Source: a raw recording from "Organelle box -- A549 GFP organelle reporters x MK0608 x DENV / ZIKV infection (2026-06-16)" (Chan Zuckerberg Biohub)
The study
Live human A549 lung adenocarcinoma cells carry one GFP organelle marker and one mCherry virus reporter. Wells are uninfected or infected with the matching virus (dengue or Zika), and receive MK-0608, an inhibitor of viral genome replication, or DMSO vehicle.

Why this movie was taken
It is one field of several from well B6, uninfected with 30 µM MK-0608, a drug-without-virus control; companion wells cover uninfected DMSO and Zika with DMSO or drug. Top left: GFP-tagged G3BP1, a stress-granule marker (maximum projection, which may miss part of the cell depth). Top right: label-free phase, one plane. Bottom left: mCherry pAL17, a Zika translocation sensor; from general knowledge, such sensors are anchored in the endoplasmic reticulum and move to the nucleus when cut by viral protease. Bottom right: merge, GFP green, mCherry magenta. Spinning-disk confocal, 0.353 µm per pixel. Four frames, at 0, 6, 12 and 18 h after the first, so cells can move, divide or detach unseen. Fluorescence is shown at gamma 0.7 with fixed contrast; the brightest parts can saturate. Bleaching, drift and focus are uncorrected. The field was not chosen for its content and may be uneventful.

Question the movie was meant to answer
In uninfected cells given MK-0608, how do G3BP1 distribution, the sensor's location and the cells' appearance compare across 18 h?

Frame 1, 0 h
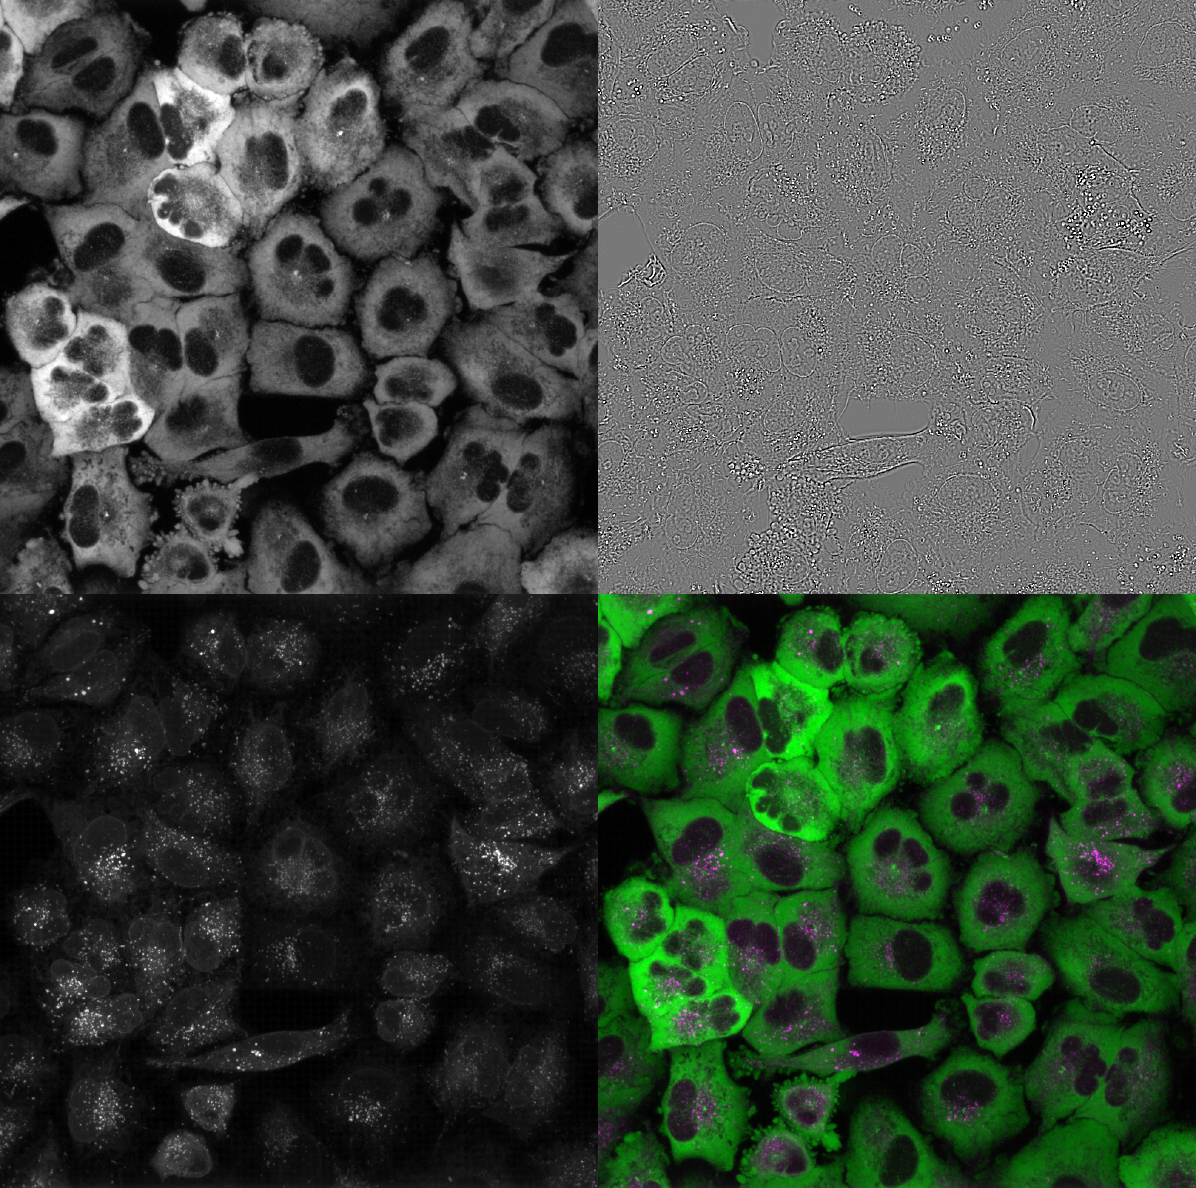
These A549 cells hold G3BP1, an RNA-binding protein, dispersed in the cytoplasm. From other work, when stress stalls translation, released mRNAs help G3BP1 condense into stress granules, and flaviviruses, Zika included, can interfere with that (PMC6613768). The pAL17 sensor should stay on ER membranes unless Zika protease cuts it and its mCherry part enters the nucleus, as a similar dengue reporter does (PMC9640912). MK-0608, a nucleoside analogue, targets the viral RNA polymerase; with no virus here, the well tests whether the drug alone disturbs either reporter or the cells.

At this point neither reporter signals stress or cleavage. G3BP1 fills the cytoplasm smoothly and is kept out of the nuclei; roughly a quarter of the cells have one or two small bright juxtanuclear spots, unlike a field-wide granule response. Expression differs several-fold between neighbours. The sensor faintly outlines nuclear envelopes, as an ER protein would. Nuclear interiors carry a weak signal, typically no brighter than the diffuse signal around them, perhaps from ER above and below. Much of the sensor sits in perinuclear puncta, probably lysosomes or aggregates holding mCherry, which resists acid and degradation.

The cells form a nearly confluent, spread sheet, with a few rounded cells carrying blebbed margins. Many nuclei look lobed or multiple. Some cells have separate nuclear envelopes, suggesting past failed or faulty divisions; others have one smoother nucleus that only looks split where G3BP1-rich cytoplasm overlies it in projection. Uninfected DMSO fields contain such nuclei too, so they do not require the drug.

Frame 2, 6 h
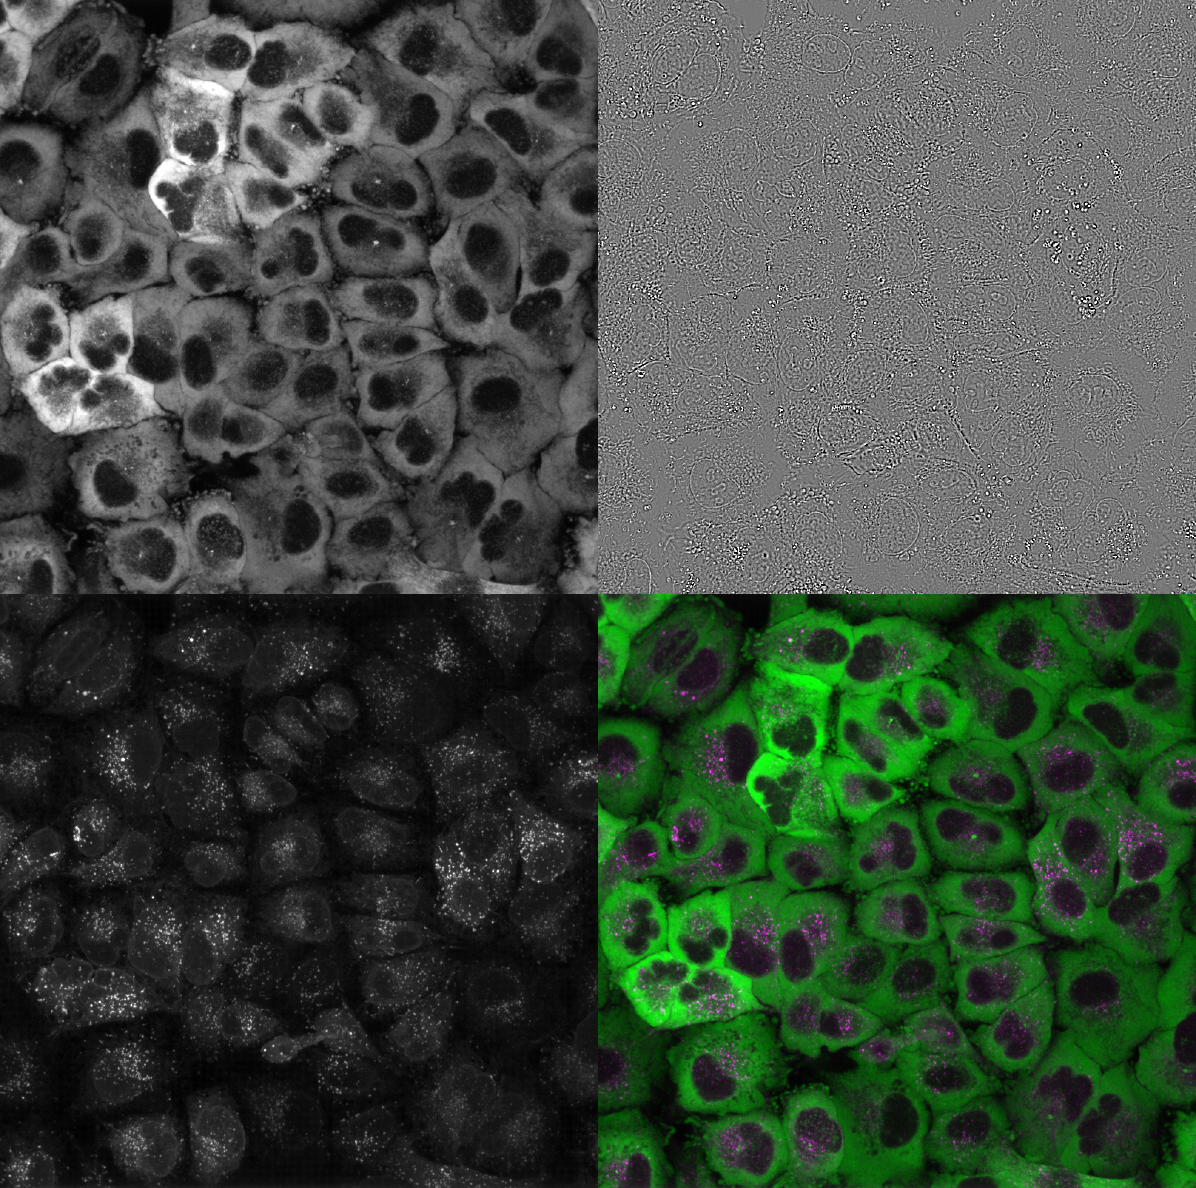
The A549 sheet is packing tighter and dividing: the two open gaps have largely closed, with clearly cell-free area falling from about 7% to under 2% of the field, and the cell number has risen from about 54 to about 70. Where a large cell with a three-part nucleus sat near the centre, two similar cells now lie side by side, each with one bright juxtanuclear G3BP1 spot. A nearby rectangular cell beside the gap has likewise been replaced by a matched, dim pair. These look like daughters, so division probably contributed, although no cell is caught in mitosis in this frame and cells could also have migrated in. Either way, the drug has not stopped growth or movement here.

Where two blebbed cells sat at the lower edge, two spread cells now lie. If they are the same pair, they were probably respreading after division rather than dying. Lobed and multiple nuclei persist.

G3BP1 stays diffuse, with the isolated juxtanuclear spots still present in some cells but no multiple granules, so stalled translation is not evident. The high-expressing cluster keeps its bright signal, consistent with stable differences between cells. Sensor puncta remain perinuclear and nuclear signal stays no higher than the diffuse signal around it in most cells, as expected without viral protease.

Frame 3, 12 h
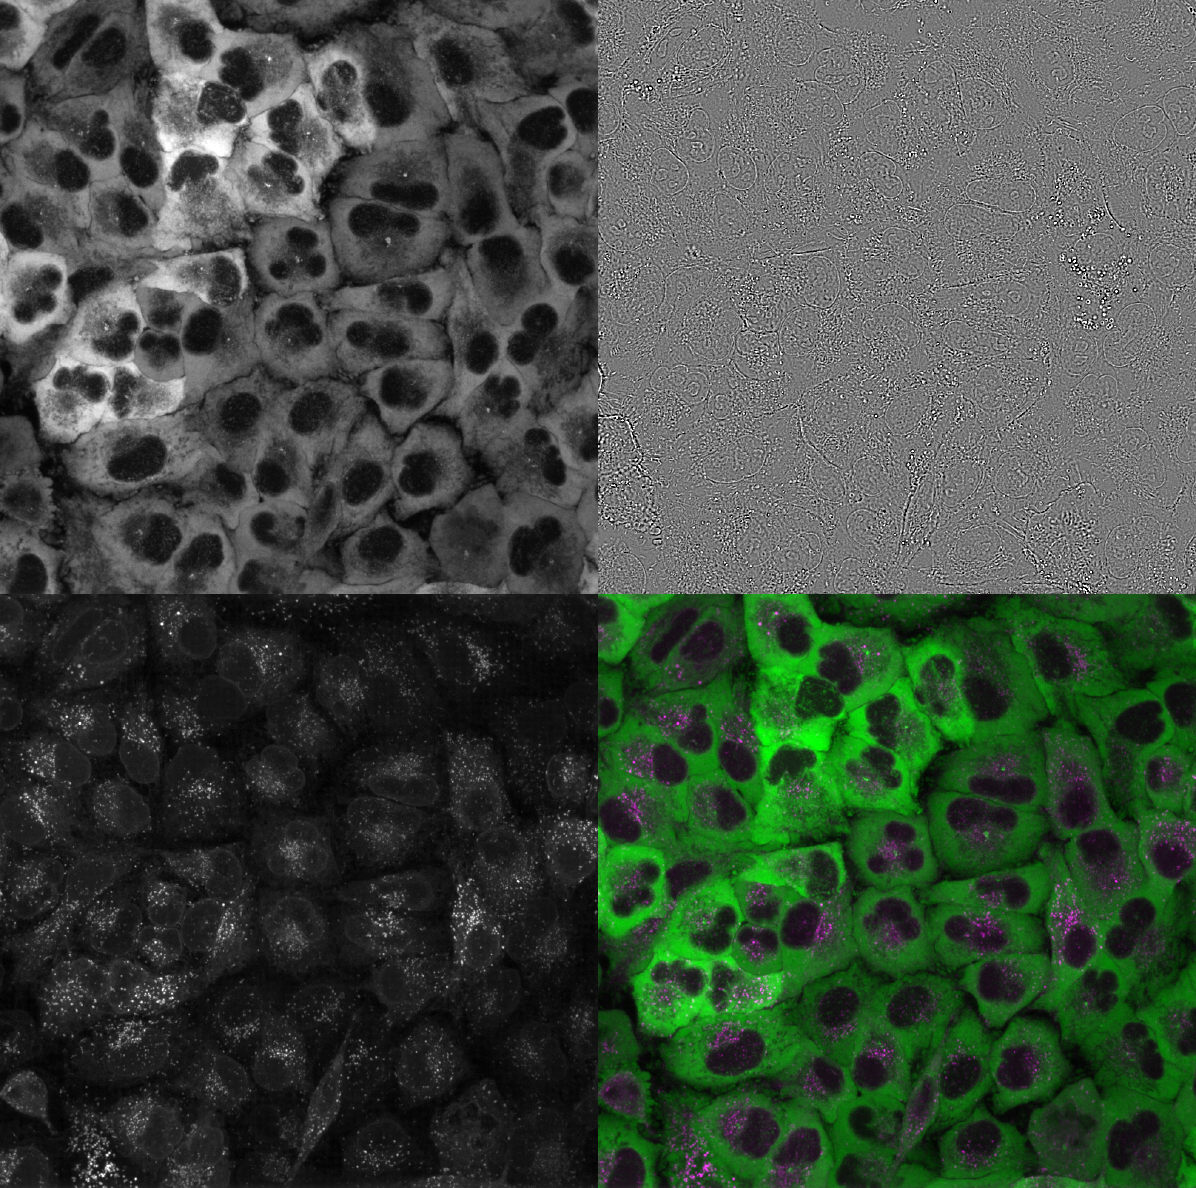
A549 division under MK-0608 is now caught directly. Where a cell with a lobed nucleus lay six hours earlier, a cell has entered mitosis: it has lost its G3BP1-free nucleus and phase-visible nuclear outline, G3BP1 has mixed into the central region, and the sensor-bearing membranes surround irregular dark patches, probably condensed chromosomes. If it is the same cell, a lobed nucleus did not prevent mitotic entry.

The sheet keeps rearranging, although the cell number is still about 70. The small gap near the lower edge has closed, and a slender, sensor-rich cell now lies wedged between neighbours. The central pair carrying juxtanuclear G3BP1 spots has enlarged, so crowding is not shrinking every cell. Two small, similarly dim cells beside the bright cluster stand where one dim cell with a large nucleus was, and are probably its daughters.

Lobed nuclei remain common but are not measurably more numerous. Some curve around a central patch of sensor puncta, probably lysosomes gathered at the microtubule-organizing centre, which may indent the nucleus. Faulty mitosis is another explanation; similar nuclei occur in uninfected DMSO wells.

G3BP1 otherwise remains diffuse. The central pair's spots appear to have lasted six hours, which favours a stable centrosomal or aggregate deposit over transient stress granules. Most nuclei still show no sensor accumulation; the sensor's more even signal in a few slender or small cells probably reflects their shape, not cleavage.

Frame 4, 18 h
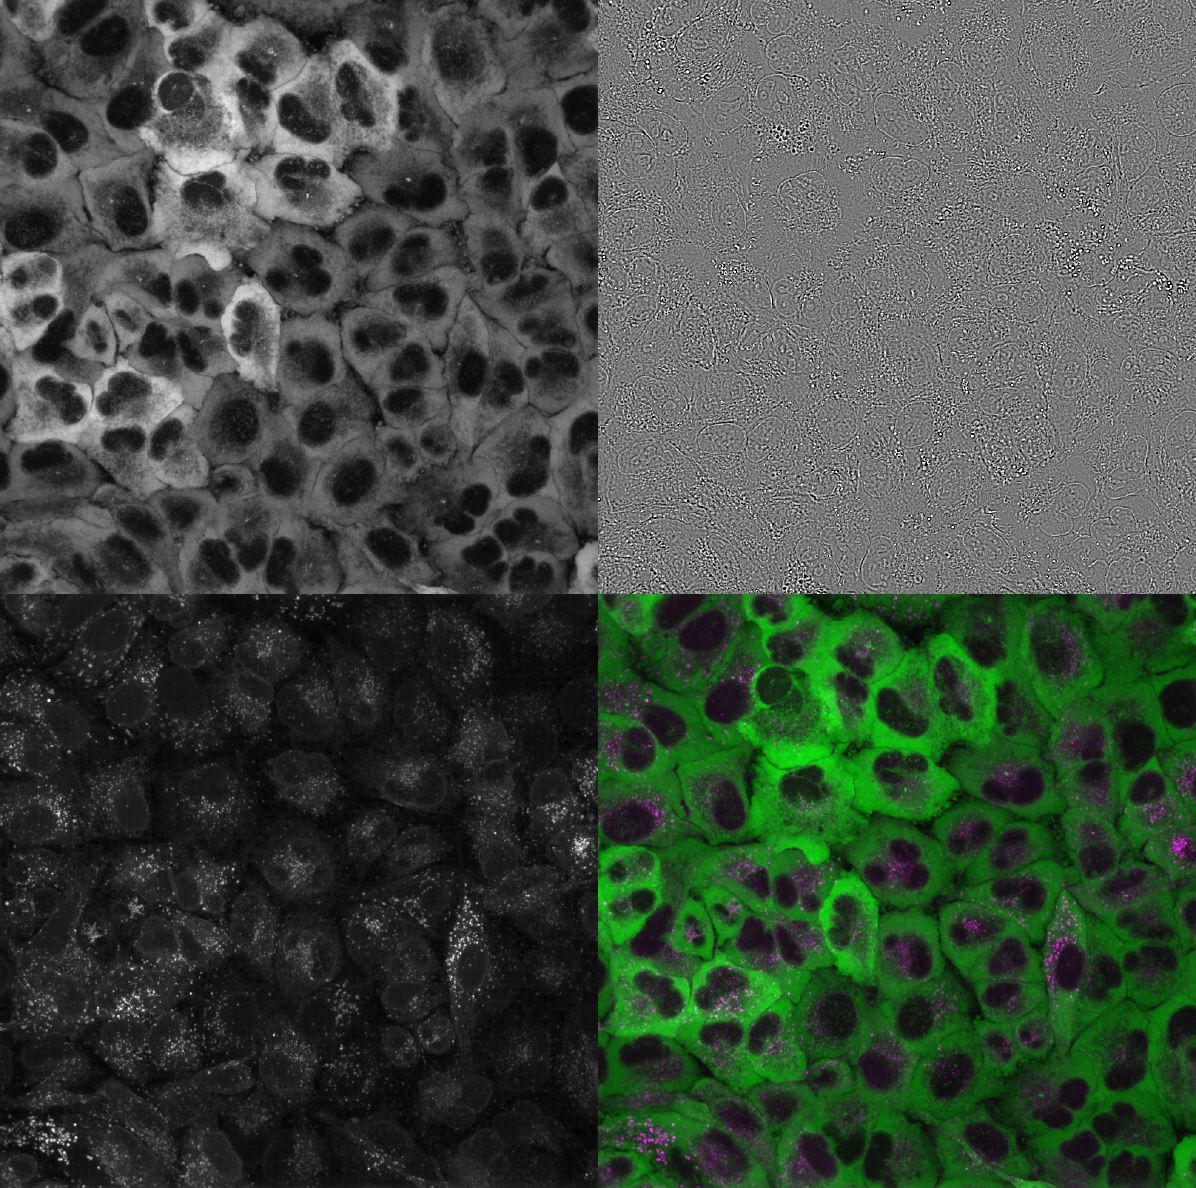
The A549 sheet has grown denser under MK-0608, from about 70 to about 86 cells in the field, and division contributes. Beside the lower high-expressing cluster, two small adjacent cells each hold only a compact bar of G3BP1-poor material, too narrow for an interphase nucleus, with sensor puncta gathered around it. They are probably daughters in late telophase. Another small, rounded pair has small nuclei and has probably just divided. Near the centre, one of the enlarged pair appears to keep its juxtanuclear G3BP1 spot, while two smaller, matched cells lie below it, probably daughters of its partner; neither has an equally bright spot, so such deposits may not survive division intact. Migration may also add cells.

In the upper high-expressing cluster, one cell contains a smooth, round, G3BP1-poor body with a sharp rim. Phase contrast shows a nuclear outline holding nucleolus-like bodies there, so it is most likely part of the nucleus, with G3BP1-rich cytoplasm overlying the rest. Below, cytoplasm rich in G3BP1 bulges between neighbours, probably as a local protrusion. The slender cell with many sensor puncta has tapered further.

Even with crowding, G3BP1 forms no field-wide granules and most nuclei do not accumulate the sensor. Over 18 h, neither reporter gives evidence of sustained drug-induced stress or cleavage; brief granules could be missed. Lobed nuclei also occur in the DMSO wells; whether growth rate differs has not been settled by one field.

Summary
G3BP1 reports translational stress by condensing with released mRNA into granules. The ER-anchored sensor should reach the nucleus only after viral protease cuts it. MK-0608 targets the viral polymerase, so without virus these cells should show only its off-target effects.

At 0 h about 54 A549 cells formed a nearly confluent sheet with two open gaps, a few blebbed cells and many lobed or multiple nuclei. By 6 h the gaps had largely closed and about 70 cells were present, including matched pairs where single cells had been. At 12 h the number was similar, the sheet was still rearranging, and one cell was entering mitosis. By 18 h there were about 86 cells, including a probable telophase pair. Division contributed, and migration probably did too.

G3BP1 stayed diffuse and cytoplasmic throughout in non-dividing cells, apart from isolated juxtanuclear spots, and clusters of high-expressing cells persisted. The sensor remained as faint nuclear outlines and perinuclear puncta, probably partly lysosomal mCherry, with a weak signal inside nuclei.

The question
Largely answered for this field. At all four times G3BP1 is diffuse, without field-wide granules, and the sensor does not accumulate in most nuclei: bright G3BP1 spots number about 30 to 40 per field, and median nuclear sensor signal is about 0.9 of the diffuse signal around the nucleus. The 0 and 18 h frames show this best: neither reporter changes compartment, while the cells become smaller and more crowded. Two uninfected DMSO fields have overlapping values and similar lobed nuclei. Both readouts can respond: in a Zika field given DMSO, spots rose from about 27 to over 370 by 18 h, and about half the nuclei concentrated the sensor from 12 h. Sustained stress or sensor cleavage is therefore unlikely here, but granules lasting less than six hours could be missed. Cells still divide under MK-0608; whether it slows them needs matched starting density and more wells, since the two DMSO fields began sparser.

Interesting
1. Lobed or multiple nuclei are common, some curving around sensor puncta. They could reflect faulty mitosis, or indentation by organelles gathered at the centrosome. Some are truly separate nuclei; others look more divided in the G3BP1 projection than their envelopes are. They occur with and without drug and do not become more frequent. Frequent imaging with DNA, centrosome and lysosome markers would separate these causes.

2. Juxtanuclear G3BP1 spots seem to last at least six hours in the central pair (6 to 12 h), and probably to 18 h in one cell. The other cell appears to have divided by 18 h, and neither probable daughter has an equally bright spot. This suggests a centrosomal deposit or aggregate that can be lost or diluted at division, rather than a transient granule. DMSO cells have similar spots. I am moderately sure they persist, less sure what they are. Pericentrin and eIF3 staining, cycloheximide (which dissolves stress granules) and photobleaching would test this.

3. A cell standing where a lobed-nucleus cell lay at 6 h is in mitosis at 12 h, so irregular nuclei may not stop division. I am fairly confident of the mitosis, less of the cell's identity. Whether its chromosomes separate evenly is unknown; minute-scale imaging with a DNA marker would show this, and whether lobed nuclei re-form in the daughters.

